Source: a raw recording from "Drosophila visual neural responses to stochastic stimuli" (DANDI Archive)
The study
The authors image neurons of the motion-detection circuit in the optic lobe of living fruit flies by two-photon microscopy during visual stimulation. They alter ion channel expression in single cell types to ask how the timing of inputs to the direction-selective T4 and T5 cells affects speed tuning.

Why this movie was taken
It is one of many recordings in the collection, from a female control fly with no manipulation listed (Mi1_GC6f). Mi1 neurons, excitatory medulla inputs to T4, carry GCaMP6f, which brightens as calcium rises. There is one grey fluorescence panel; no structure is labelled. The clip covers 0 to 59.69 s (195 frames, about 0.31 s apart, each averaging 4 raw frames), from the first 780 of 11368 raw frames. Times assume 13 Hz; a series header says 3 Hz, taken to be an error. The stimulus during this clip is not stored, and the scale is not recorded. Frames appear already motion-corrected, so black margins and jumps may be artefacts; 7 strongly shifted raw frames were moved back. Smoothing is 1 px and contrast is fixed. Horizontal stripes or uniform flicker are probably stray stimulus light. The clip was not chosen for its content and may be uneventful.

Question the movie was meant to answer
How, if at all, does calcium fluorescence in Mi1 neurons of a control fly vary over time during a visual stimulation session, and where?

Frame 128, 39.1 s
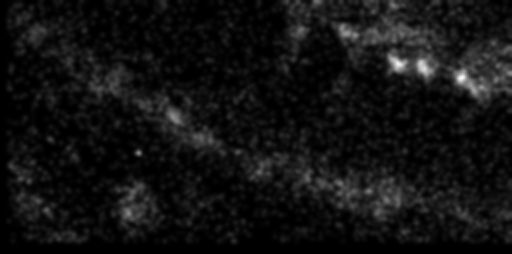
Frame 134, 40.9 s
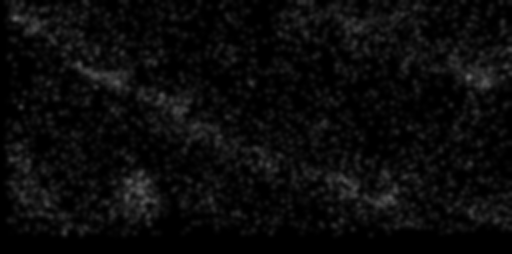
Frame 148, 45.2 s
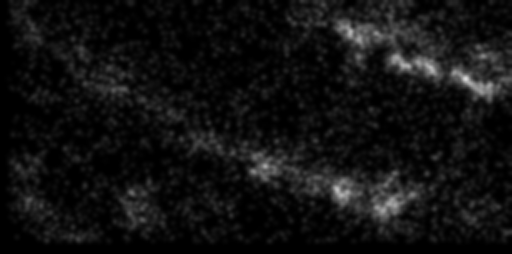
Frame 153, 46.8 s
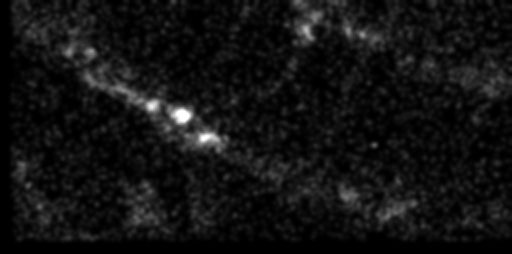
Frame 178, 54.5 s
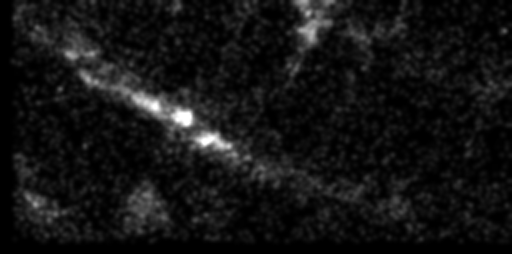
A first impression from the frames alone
Mi1 column blocks hand activity over in one order, then the reverse, then the first again. Seen: the inner block leads at 38-40 s, the outer block leads at 45-47 s, and the inner block leads again at 54-56 s. Both rows follow the same block order, although the band at 39-40 s makes no simple sweep. Established: Mi1 neurons are columnar and retinotopic and respond to brightening. Inference: bright bars or edges crossed the receptive fields in opposite directions. The opposite changes in the two blocks rule out focus, gain or stray light as the only cause. The stimulus record is missing, so ordered flashes remain possible.

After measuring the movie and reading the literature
Fly visual columns light up in opposing orders
In two control flies, neighbouring columns of visual neurons brightened in one order and, seconds later, in the opposite order, probably because bright bars crossed the fly's view in opposite directions, as a map of visual space should show; the stimulus record itself is missing.

What is untested comes first: the stimulus log is missing, so motion, direction and bar shape are inferred, and order over the later repeats of this recording could not be examined.

Mi1 neurons report brightening and form a map of visual space (established knowledge). A bright object crossing the view should light columns in order, and in reverse when it returns. In this movie the inner and outer halves of the Mi1 rows do change order in 3 of 3 listed events: inner leads by 3.57 frames (1.1 s), outer by 3.93, inner by 3.37. In 7 of 7 full-field flashes the lag is at most 0.20 frames, and unsaturated pixels agree. The observation holds.

It needs narrowing. An earlier event, frames 82-86, drives only outer columns, so 3 of 4 post-flash events have a two-block order. The first and third passes do not agree inside the outer block, so they need not share one axis. Within blocks, the mirror relation of the second and third passes holds in the band (r=-0.75 and -0.53) but not in the upper row (r=-0.06); the strong whole-row correlation mostly reflects two clusters.

Stray display light partly replaces the log. It rises in 4 of 4 events by 5-7 units against 50 for flashes, even in cell-free pixels beside the silent block. One other control fly, rec_15982819, has a matching light sequence offset by 42-43 frames (r=0.86-0.88; null p about 0.001). There the activity runs as smooth sweeps, with the matched second and third passes mirrored (r=-0.975 and -0.964, slopes -1.10 and -0.95) and the two earlier passes forming another opposed pair (r=-0.94). That is 2 of 2 pairs in 1 of 5 movies opened; the other four come from later epochs and test nothing. Its first-versus-second pass order in the image differs from this movie's, so the exact triplet does not repeat.

Opposed bright bars on two axes explain this best. Ordered local flashes remain possible, chiefly for the stepwise main movie. The silence of the inner block in the first passage is most simply a path that missed its receptive fields.

Could the processing have made it? Averaging four raw frames blurs timing to 0.31 s, but the lags exceed three frames. Smoothing, fixed contrast and single-plane imaging cannot reverse block order; the single plane may make a sweep look stepwise. The clip holds only one instance of each pass.

The source paper could not be opened; the record's abstract is silent. The nearest opened paper, PMC13211874, has Mi1 ON responses and localized receptive fields. The finding is real in these two control flies, and expected.

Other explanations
1. Ordered local flashes or patches at fixed places: fits the stepwise main movie. Against: continuous mirrored sweeps in rec_15982819 with slopes near -1. Not excluded without the log. 0.09.
2. Spontaneous wave or network activity: against, events coincide with stray light in 4 of 4 cases and with the second fly's programme at a fixed offset. 0.01.
3. Movement, focus, gain, saturation or stray light as the cause of the brightening: against, opposite block changes at once, 7 of 7 flash controls near zero, registered frames, unsaturated pixels agree. Stray light is real but is about 3-5 units on average against calcium changes of about 70-470. 0.02.
4. Moving light edges rather than bars: stray light falls within about 5-6 s with no long plateau, favouring a bar; not excluded and counted in the main explanation.

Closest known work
PMC13211874 (opened by passages) is nearest: same, GCaMP6f in Mi1 under two-photon imaging with full-field ON flashes and localized receptive fields from noise bars; bars or edges moving in four to eight directions shown to C2/C3 or T4/T5; retinotopic lamina input to the medulla stated. Differs: no site-by-site order across Mi1 columns in the passages read. What is left as new is only the display of the order in raw data and the use of stray light to align two recordings; no new biology. PMC8371135 (passage only): places Mi1 as a central T4 input. Not opened: PMC12488493 (abstract opening; T4/T5 preferences across the field of view) and PMC5582866 (abstract opening; T4/T5 directional tuning). PMC4243710 and PMC5606228 are not available.

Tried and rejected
First registration call failed on an unsupported argument; replaced by bounded cross-correlation. E1, E2, E3 as repeats along one axis: not supported, E1 and E3 disagree inside the outer block. The whole-row r of about -0.98 in the main movie as proof of a mirrored sweep: withdrawn, it mostly reflects two clusters. Dark-pixel rise as calcium haze only: rejected, present in middle and left pixels, the latter while the left block is silent, though a haze component exists on the right and some may remain elsewhere. Aligning the two control movies by raw frame number failed; they align at a 43-frame clip offset. Later-session movies give no test.

